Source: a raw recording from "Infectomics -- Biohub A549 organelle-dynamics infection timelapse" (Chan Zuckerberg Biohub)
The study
Live A549 human lung adenocarcinoma cells carrying a fluorescent organelle reporter are imaged over time on Mantis, a label-free and light-sheet fluorescence microscope, uninfected or infected with Zika or dengue virus. With this marker there are 12 uninfected, 12 dengue and 6 Zika fields.

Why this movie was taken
It is one field of that collection, made to follow organelles and infection together; it was not chosen for what it shows. Cells received dengue virus at MOI 5. Top panel: fluorescence, green = SEC61B (endoplasmic reticulum), magenta = mCherry viral infection sensor. From general knowledge, not the record, such sensors are anchored in the endoplasmic reticulum and move into the nucleus once cut by the viral protease. Bottom panel: label-free phase of the same field, one plane. 50 frames, 30 min apart, from 4 to 28.5 h after infection (taking the archive's time as the first frame); 0.170 µm per pixel. Frames 43-45 are empty and black. The fluorescence is a projection that may miss part of the cells' depth, shown at gamma 0.7; the brightest parts can saturate. Bleaching, drift and focus are uncorrected. Other fields of this well may overlap.

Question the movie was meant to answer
Do the distribution and brightness of the sensor and the ER marker, and the cells' shape and number, change over this period, and if so when and in which cells?

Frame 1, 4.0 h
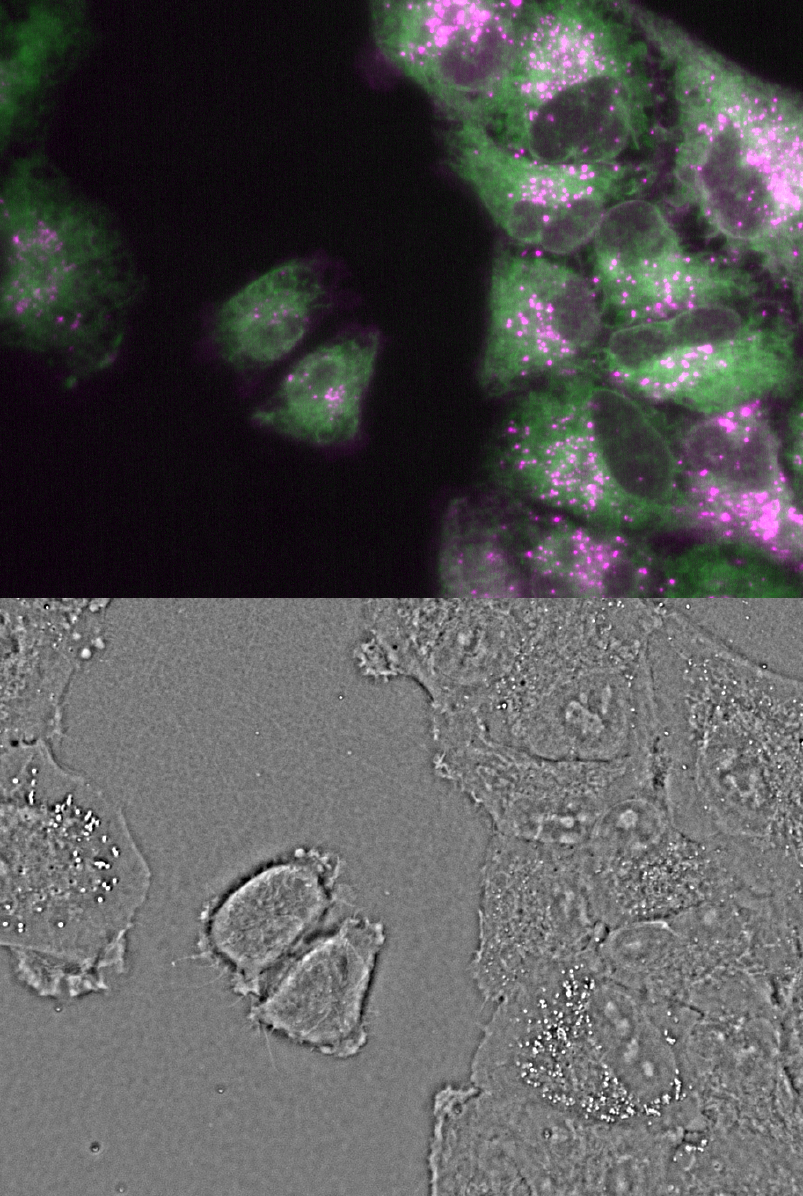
These A549 lung epithelial cells carry two reporters. SEC61B, part of the translocon that passes new proteins into or across the ER membrane, outlines the ER and the nuclear envelope continuous with it. The sensor is probably held at the ER until the dengue protease NS2B3 cuts it and frees mCherry to enter the nucleus. Dengue is known to translate its genome as one polyprotein on ER membranes, cut it partly with that protease, then remodel the ER into replication sites, so the experiment can follow protease activity and the organelle it exploits together.

At 4 h, no cell shows clear sensor activation: nuclei remain darker than the surrounding cytoplasm, with only a haze that may come from the projection. Diffuse mCherry follows the SEC61B network, as expected for uncut, ER-held sensor. The rest gathers in bright puncta beside nuclei, possibly mCherry accumulating in lysosomes, which resist digesting it; uninfected cells carry the same puncta, so they do not indicate infection. Reporter levels differ widely between neighbours, so each cell needs its own baseline.

The ER looks intact, as a dense perinuclear mass thinning into a peripheral network. Most cells lie flat in a cohesive island with a free edge and visible nucleoli; some hold refractile granules, perhaps lipid droplets. Two small, matched cells in the gap, trailing thin fibres, are probably recent daughters still respreading.

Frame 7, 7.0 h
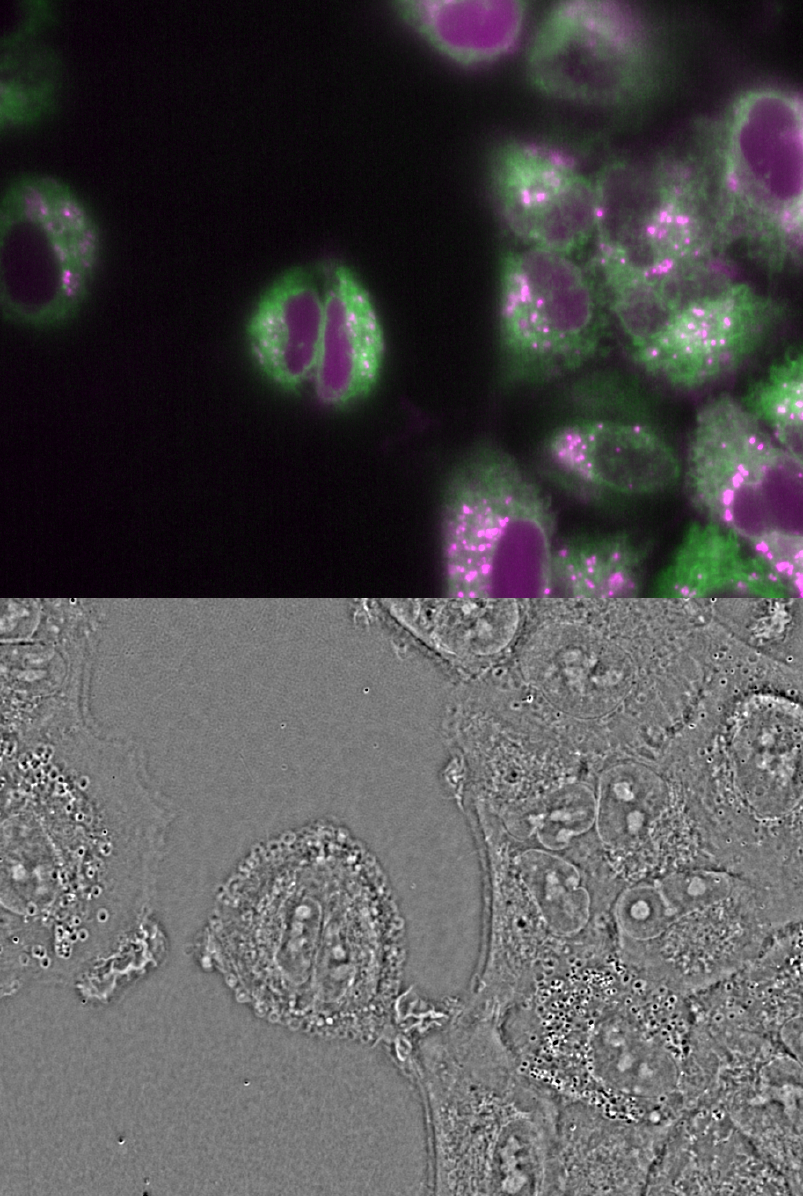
MCherry is now entering nuclei, at different rates in different cells. The nuclear haze strengthens from about 5 h in the two gap cells and more gradually at the island's edges, and by 7 h several nuclei are evenly filled. The large granule-rich cell still has a dark nucleus ringed by SEC61B, so it shows no clear activation. This patchiness fits some cells accumulating viral protease before others. Basal cleavage or leaky import is unlikely to explain it, because nuclei in uninfected fields carrying this sensor stay dark throughout. The onset is still early: a similar ER-anchored dengue sensor in U2OS cells began to move at about 8 h (PMC9640912). The final step at 7 h is partly exaggerated, because the fluorescence depth shifts and the thin peripheral ER drops out; that is not ER collapse.

The gap pair spreads, joins into one rounded cluster and regains clear nucleoli, supporting recent division. Their nuclei fill almost together, perhaps because sisters inherited similar sensor and virus loads, though nuclear rebuilding after mitosis could contribute. Nearby, an island cell extends a ruffling edge toward them.

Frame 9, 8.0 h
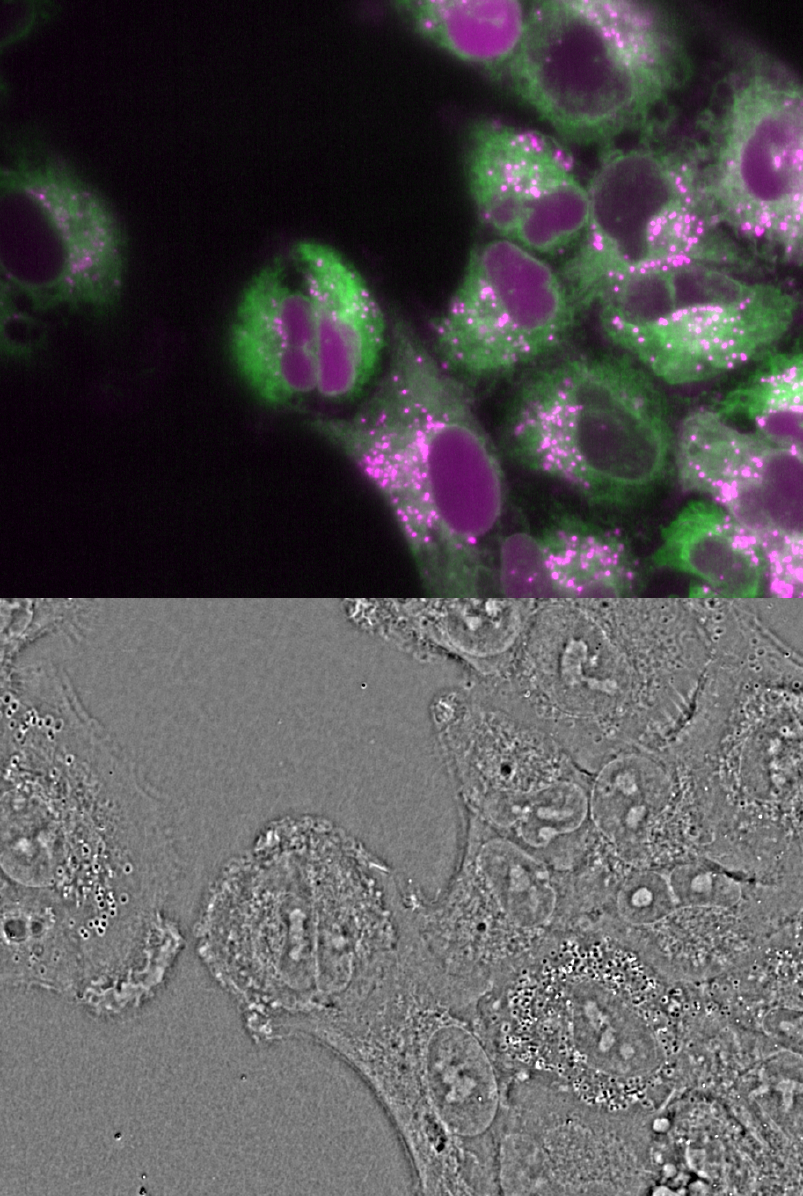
The island cell that was ruffling toward the gap pair has now reached it. By 7.5 h its lamella meets the pair, and by 8 h it forms a broad bridge beneath it, with the nucleus and sensor puncta following into the extension. This probably reflects actin-driven protrusion followed by forward movement of the cell body; A549 cells also migrate without infection. The granule-rich cell across the gap keeps reshaping its ruffles as it approaches from the other side.

mCherry remains in the nuclei that already held it, and two smaller island-edge cells now show more distinct nuclear filling. The central granule-rich cell still has a largely dark nucleus despite many puncta, so puncta and nuclear entry remain separable. Some of the gain reflects recovered fluorescence depth, so it does not establish faster cleavage.

The peripheral SEC61B network reappears, supporting the earlier reading that it had not collapsed. One nucleus of the pair looks pinched, perhaps from crowding or an infolded envelope.

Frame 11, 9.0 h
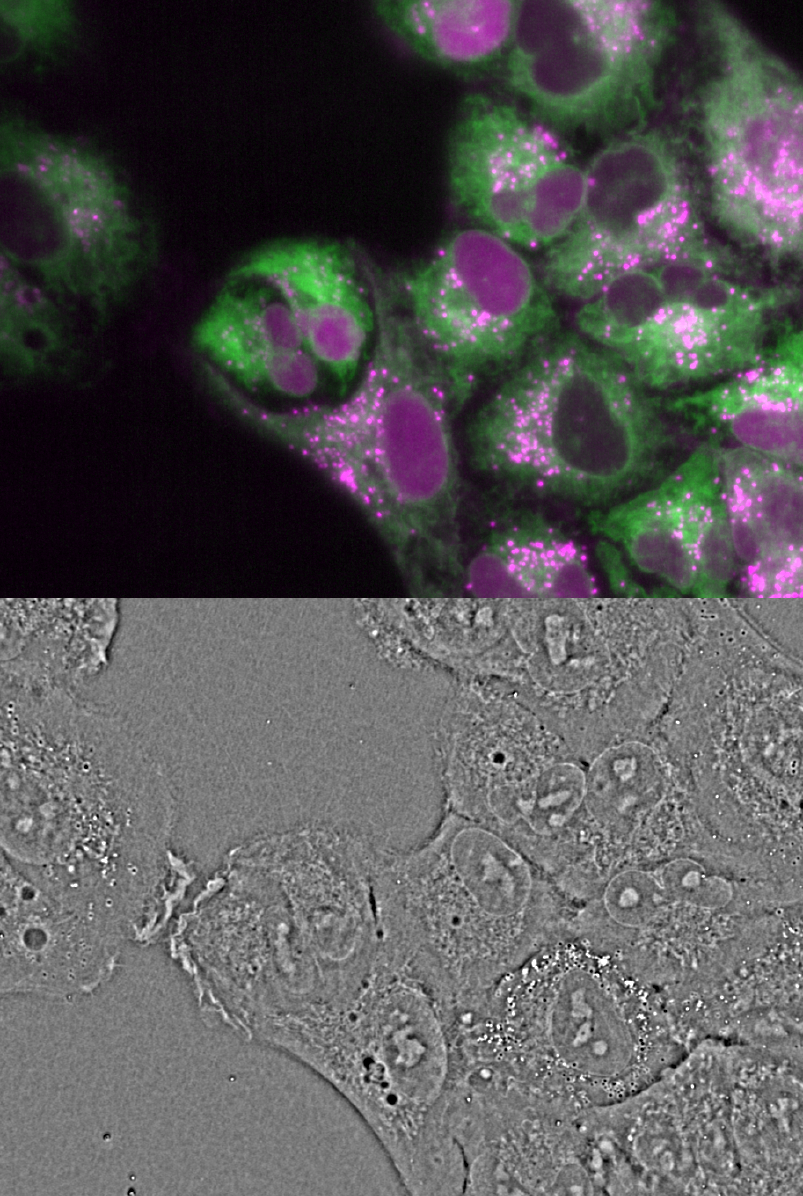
The cells are closing the gap by migration. The bridging island cell carries its nucleus and sensor puncta further toward the pair, while its lamella extends around the pair and ends in bright ruffles. By 9 h those ruffles meet the ruffling edge of the granule-rich cell opposite. Actin-driven protrusion probably powers this. Lasting adhesion is not yet shown, and a second ruffling cell is entering the open space from the far side.

The pair flattens and its nuclei reorganize: the pinched nucleus now looks like two rounded lobes, the sister nucleus becomes rounder, and the straight border between them is replaced by a curved gap in SEC61B. Crowding and cytoskeletal forces may be turning them, but separate small nuclei cannot be excluded. An indented island-edge nucleus also smooths into an oval, so nuclear shape here is flexible.

Sensor activation has not reached new cells but deepens in those already active. Nuclear mCherry rises by roughly a fifth to a quarter in one gap cell and in two island-edge nuclei, while the central granule-rich nucleus stays at its starting level. Migration and shape change are therefore not tracking protease activity.

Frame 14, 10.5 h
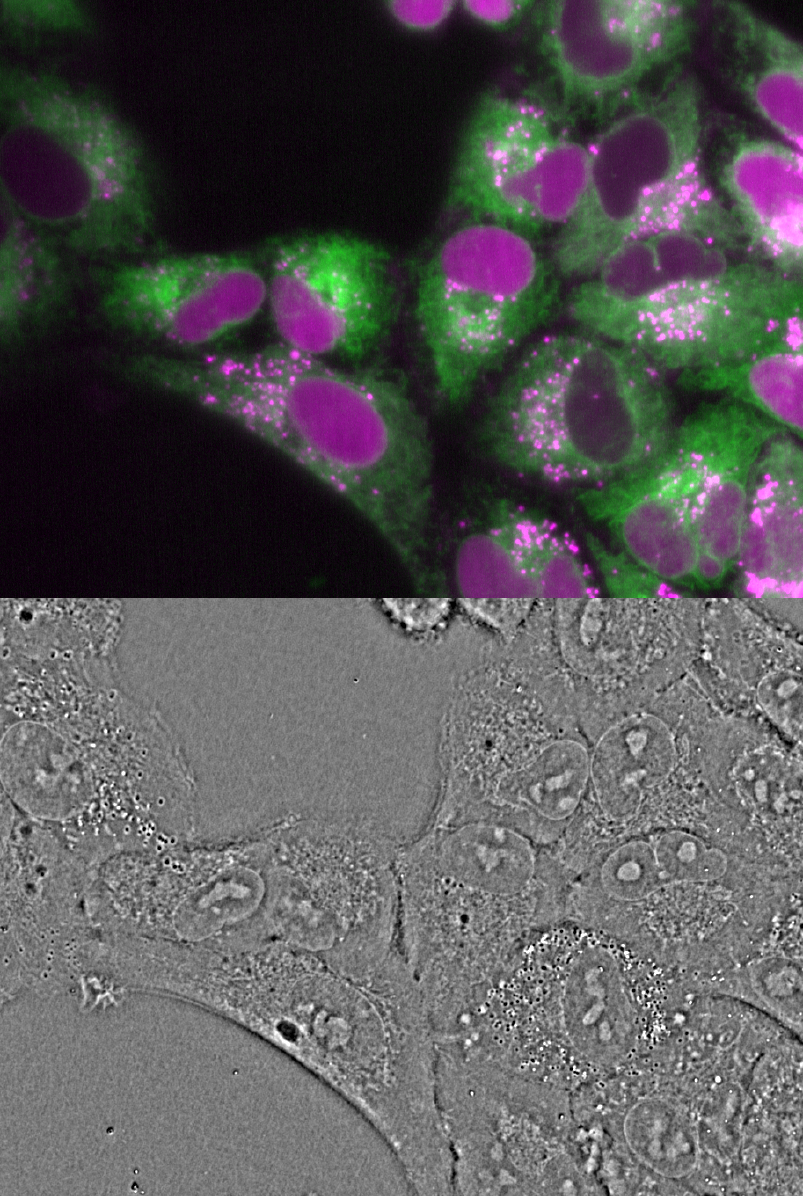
The two reporters now separate the cells more sharply. mCherry builds up further in the bridging cell and several island-edge nuclei, while the central granule-rich cell and its two upper neighbours stay largely dark. Because those neighbours lie in the same field, a uniform focus change cannot explain all of it. Diffuse mCherry also fades from the ER of a strongly filling island-edge cell while its SEC61B holds, so the ER-bound sensor is being used up as the nucleus fills. Uneven cleavage by viral protease fits best, because uninfected cells keep both dark nuclei and a sensor-bearing ER.

Two cells probably divide. One at the upper margin rounds by 9.5 h, and two rounded bodies replace it by 10 h. At the right edge, a large cell retracts, then two smaller cells show dark nuclear bands at 10 h and mCherry-filled nuclei at 10.5 h. Probably already-cleaved mCherry dispersed when the envelope broke down and was reimported, so this filling is not fresh activation.

The gap pair spreads apart, and its lobed nucleus smooths into one oval, arguing against separate small nuclei. Ruffles subside where the opposing cells meet, leaving a continuous bridge with a taut, concave free edge, probably under actomyosin tension.

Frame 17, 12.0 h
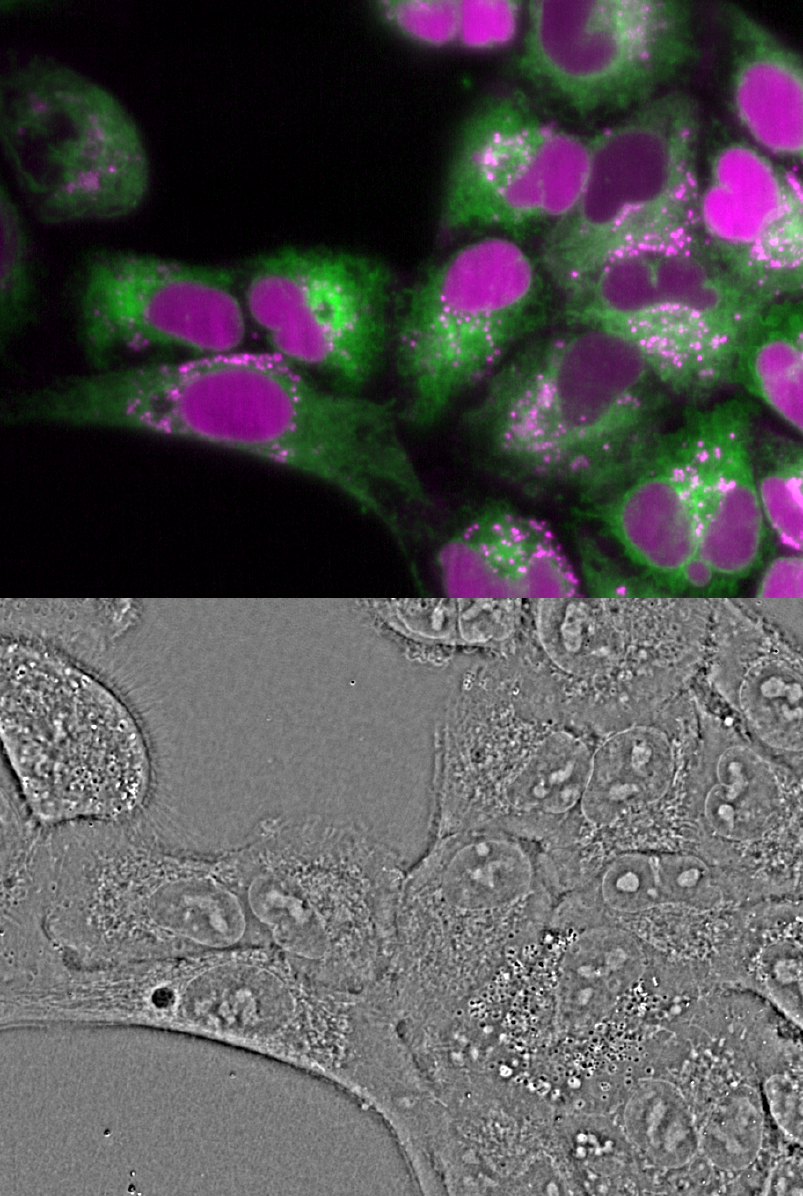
The granule-rich cell across the gap is probably entering mitosis. At 11.5 h it is still flat, with an mCherry-poor nucleus. By 12 h it has pulled in to a compact, domed body trailing retraction fibres, its nucleoli are gone, and a mottled, irregular clearing in SEC61B replaces the smooth nuclear outline. This fits envelope breakdown and ER reorganization, though stress rounding is not excluded.

A cell at the lower right edge probably divides: mCherry is diffuse around clumped puncta at 10.5 h, two compact bodies follow at 11 h, and both nuclei are filled by 12 h. This supports reimport of already-cleaved mCherry after mitosis. A nearby two-lobed or binucleate cell has a small SEC61B-ringed body also holding mCherry, probably an import-competent micronucleus.

The bridging cell travels on beneath the pair, stretching its front across the space the rounded cell vacates. The central granule-rich nucleus pinches, then smooths by 12 h. It and its two upper neighbours remain the darkest of the island, yet their nuclear mCherry has begun to creep up, most clearly in the granule-rich one. In the right gap cell the ER loses much of its diffuse mCherry by 12 h, as expected if cleavage empties the ER-bound pool.

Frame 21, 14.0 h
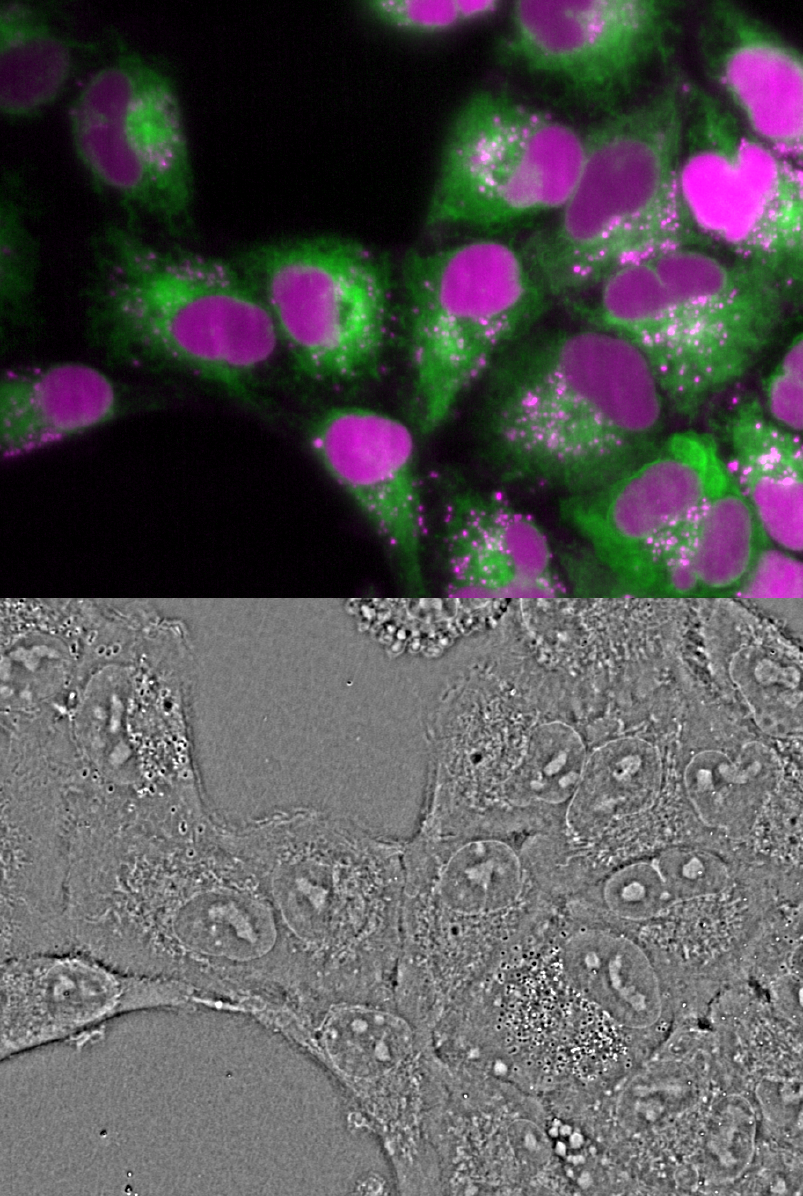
Two divisions now show how mitosis affects the sensor readout. The bridging cell still has an mCherry-filled nucleus at 12.5 h. By 13 h mCherry has spread through its cytoplasm around a dark band, probably aligned chromosomes, flanked by puncta toward the poles; the cell keeps long arms instead of fully rounding. At 13.5 h two daughters remain joined by a thin strand, their small nuclei already refilling, and by 14 h those nuclei are larger and brighter. This strongly supports release at envelope breakdown and reimport of already-cleaved mCherry.

The rounded granule-rich cell across the gap was indeed mitotic: two daughters with SEC61B-ringed nuclei appear by 13 h and flatten. Their nuclei stay comparatively mCherry-poor, as do those of dividing uninfected cells, so division alone does not produce strong filling.

The central granule-rich nucleus and its two upper neighbours gain half as much mCherry again or more without dividing, while the gap pair changes little. Sensor cleavage is therefore spreading. Because uninfected cells never fill, viral protease is the likely cause; in U2OS cells a similar sensor was half-translocated at about 14 h (PMC9640912). SEC61B also concentrates locally in the lower binucleate cell, perhaps through ER crowding or remodelling.

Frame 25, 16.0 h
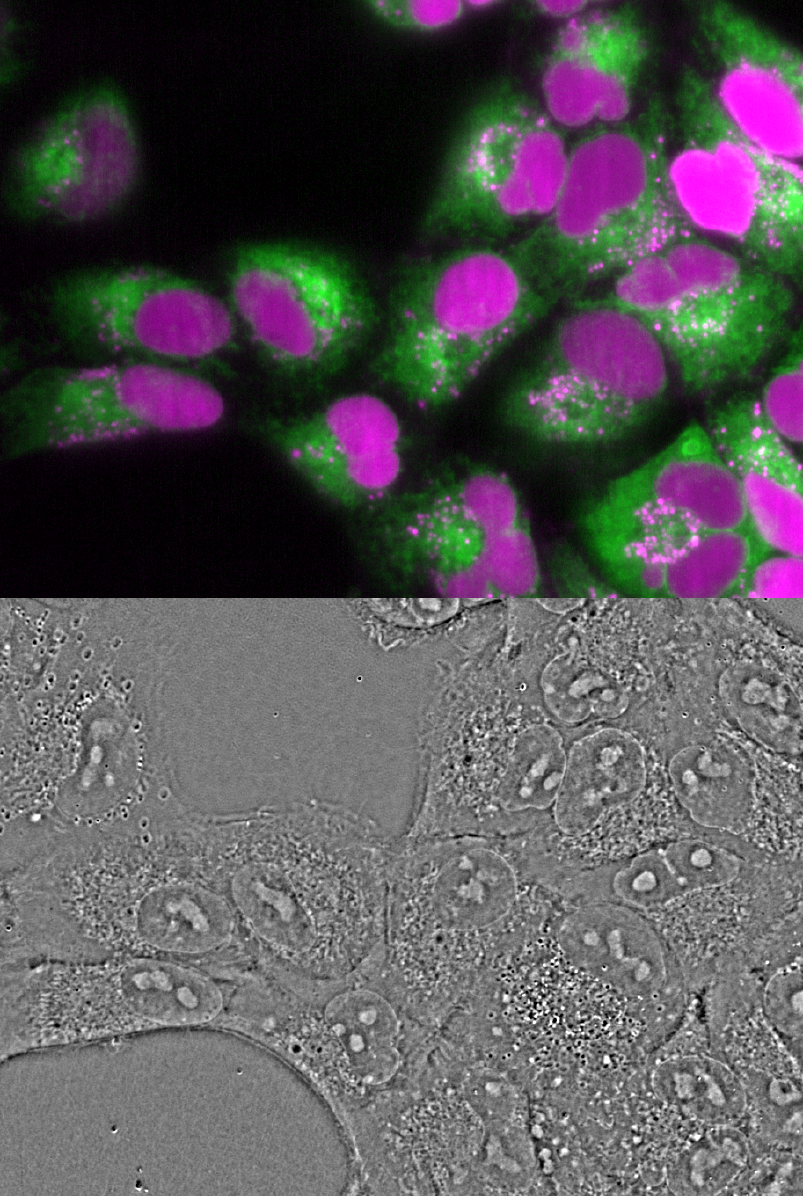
Two more cells near the upper margin pass through division. One is flat at 14 h. By 14.5 h it has rounded, with mCherry dispersed around a dark ring, probably chromosomes seen along the spindle axis. Two bodies follow at 15 h, and a daughter with an mCherry-filled nucleus reflattens by 16 h, again fitting reimport. Beside it, a blebbing cell with two filled nuclei, probably late in division, also settles.

The bridging cell's left daughter migrates back toward its sister beneath the gap pair, narrowing their separation from about 51 to 35 µm, its nucleus elongating along the free edge. Their connecting strand is no longer distinct after 15 h, perhaps through abscission.

Sensor cleavage continues in the island. Nuclear mCherry climbs by about a third or more in the central granule-rich cell and its two upper neighbours, and by less in already bright edge nuclei, while the gap pair has levelled off.

In the mCherry-poor daughter across the gap, the juxtanuclear SEC61B mass swings to the opposite side of its nucleus; centrosome reorientation could do this, but flavivirus ER compartments also move, independently of microtubules (PMC10754076). The lower binucleate cell's SEC61B concentration softens as puncta gather between its nuclei, which leaves crowding and viral remodelling both open. Peripheral ER looks thinner at 16 h, but focal depth may contribute.

